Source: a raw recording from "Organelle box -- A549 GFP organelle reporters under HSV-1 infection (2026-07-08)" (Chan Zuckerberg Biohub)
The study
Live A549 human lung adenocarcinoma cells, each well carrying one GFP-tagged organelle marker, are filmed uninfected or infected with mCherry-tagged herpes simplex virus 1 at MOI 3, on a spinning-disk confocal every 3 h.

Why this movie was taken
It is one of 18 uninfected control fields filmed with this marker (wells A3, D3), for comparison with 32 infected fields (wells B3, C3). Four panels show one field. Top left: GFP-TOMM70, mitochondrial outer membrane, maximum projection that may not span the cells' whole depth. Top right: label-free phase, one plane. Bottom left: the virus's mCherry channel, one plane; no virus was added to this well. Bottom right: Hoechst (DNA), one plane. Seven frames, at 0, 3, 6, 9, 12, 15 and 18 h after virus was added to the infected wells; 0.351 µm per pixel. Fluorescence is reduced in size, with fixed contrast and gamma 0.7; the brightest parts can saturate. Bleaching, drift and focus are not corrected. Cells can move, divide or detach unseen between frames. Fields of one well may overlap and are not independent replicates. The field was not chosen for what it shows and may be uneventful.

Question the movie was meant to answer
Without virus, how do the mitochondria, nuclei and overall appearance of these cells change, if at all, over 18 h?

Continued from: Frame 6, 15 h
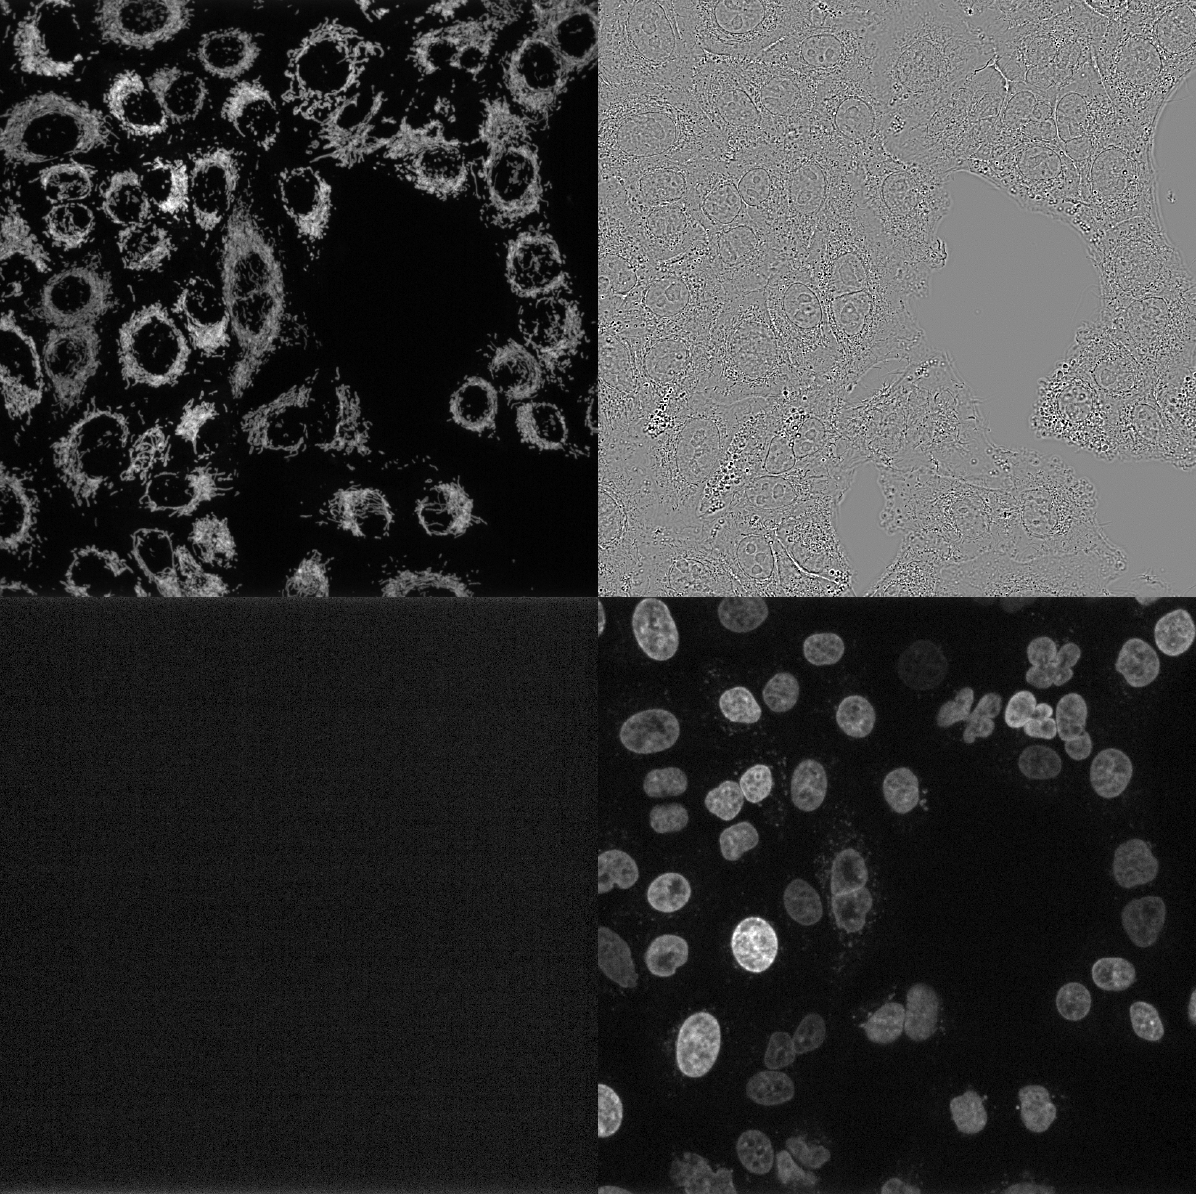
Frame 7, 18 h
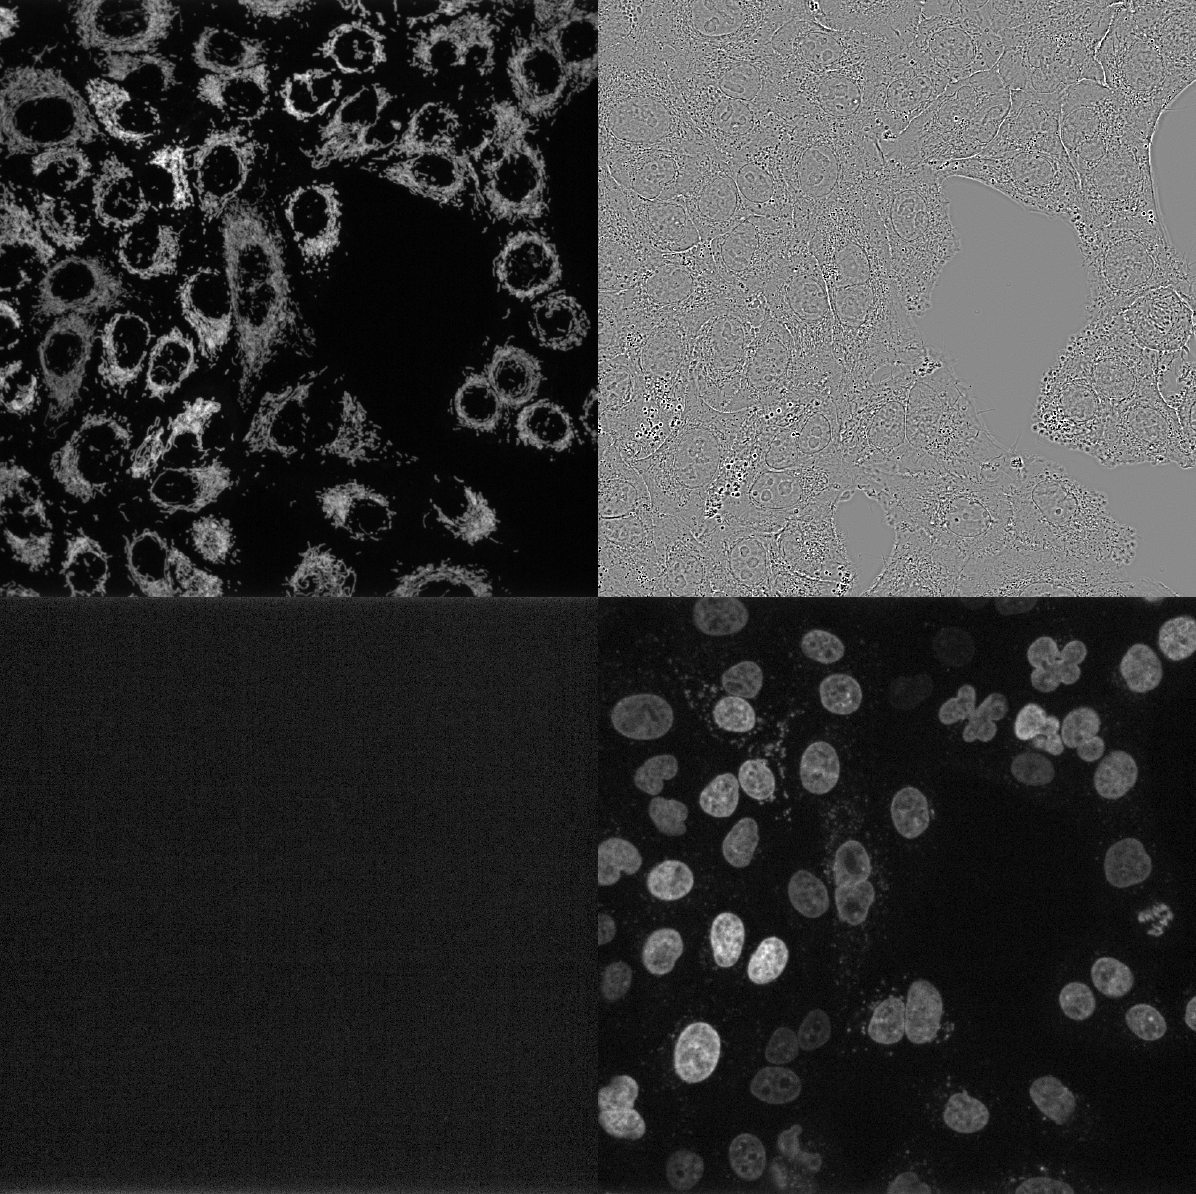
The control cells are still dividing at 18 h, now with mitosis caught in progress. At the sheet's right margin, one nucleus has become loose chromosome clumps in a rounded cell, probably prometaphase. Its mitochondria have drawn in from spread threads to a compact ring of short pieces, consistent with mitotic fission, although rounding also foreshortens threads. This nucleus was indented at 0 h, then smoothed, so early irregular shape did not keep it out of mitosis.

Four other cells probably divided unseen: the brightest round nucleus, a very faint large one, an elongated one and a bright one at the left edge have each given way to two nuclei with separate mitochondrial groups, although the last two are cut by the field's border. The first two pairs keep their parent's relative Hoechst strength.

The upper-right multilobed nuclei persist. Cytoplasmic Hoechst puncta have roughly doubled over the field since 15 h, most obviously around some cells, perhaps dye in lysosomes.

Without virus, then, nuclei mostly multiply and the sheet fills in, with open ground down from about 28% to 10%, while interphase mitochondria remain perinuclear and largely threadlike, without general collapse.

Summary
These A549 cells behaved as a living, migrating, dividing epithelial population. At 0 h the sheet was patchy, and many cells carried granular margins, probably from handling or incomplete spreading. By 3 h cells were closing open ground, and the large lower-right cell had flattened. Of the two small granular cells, one recovered at 3 h and relapsed at 6 h; both joined a flattening patch by 12–18 h and their nuclei roughly doubled in area, so they were not dying. Cells that had just divided (6–12 h) had similar beaded rims, so the pair may have been newborn sisters.

Mitosis was caught directly at 6 h, in late anaphase or telophase, and at 18 h, probably in prometaphase. Pairs of smaller nuclei replacing one larger nucleus imply other, unseen divisions throughout, with several in the upper-left sheet by 12 h. Mitochondria were parcelled between daughters, formed compact rings or clusters, then opened out as the cells respread. Between divisions they remained perinuclear and mostly threadlike. Some lobed nuclei persisted for 18 h, but others smoothed, and one right-margin nucleus that was indented at 0 h entered mitosis by 18 h. Open ground fell from about 28% to 10% of the field.

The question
Partly answered. In this field, interphase mitochondria showed no general collapse or fragmentation over 18 h; after correction for dimming, the mean length of connected mitochondrial pieces stayed near 17–19 µm, and visible changes came mainly with spreading and division (6, 9, 15 and 18 h). GFP-TOMM70 signal per mitochondrial area fell by about 30% while the area covered rose by about 45%, leaving the field total nearly flat; spreading, dilution and bleaching cannot be separated. Nuclei became more numerous (36 to about 49 segmented bodies), while the typical Hoechst signal fell by about half, through bleaching, dye loss or flattening. Two other control fields also filled in, dimmed in TOMM70 and kept dividing. Lobed nuclei, small granular cells and a probable micronucleus arose without virus, so infected wells should not be credited with these by default. Three-hour gaps hide fusion, fission and most mitoses, TOMM70 does not report mitochondrial function, and three control fields cannot represent all control wells.

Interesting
1. Several upper-right cells kept multilobed nuclei for 18 h without evident division, yet retained threadlike mitochondria. One nucleus roughly doubled its projected area as its lobes opened, and never came apart. They may be polyploid cells arrested after failed mitosis, or nuclei with excess folded envelope that has not fully flattened, since nuclear wrinkles can smooth as cells spread (PMC12910434). The persistence is clear; arrest is a guess, and lobed nuclei elsewhere did smooth. Test with DNA content, lamin imaging, p21 staining and EdU uptake.

2. One large nucleus was very faint in Hoechst, lost a further two-thirds of its signal by 15 h, and gave two faint nuclei by 18 h, whereas the brightest nucleus lost far less. Heritable dye efflux could explain this, since a Hoechst-excluding A549 side population has raised ABCG2 expression (PMC2234429), as could flattening or focus. Confidence is low. Test with an ABCG2 inhibitor and z-stacks.

3. The large lower-right nucleus had small lobes at 0 h and a separate-looking rimmed body from 3 to 12 h, before the cell probably divided by 15 h. The body may have budded from the nucleus or formed in an earlier faulty mitosis, then been inherited or reincorporated. Confidence is moderate that it was a micronucleus, low about its origin and fate. Test with H2B and lamin reporters, z-stacks and frames every few minutes.

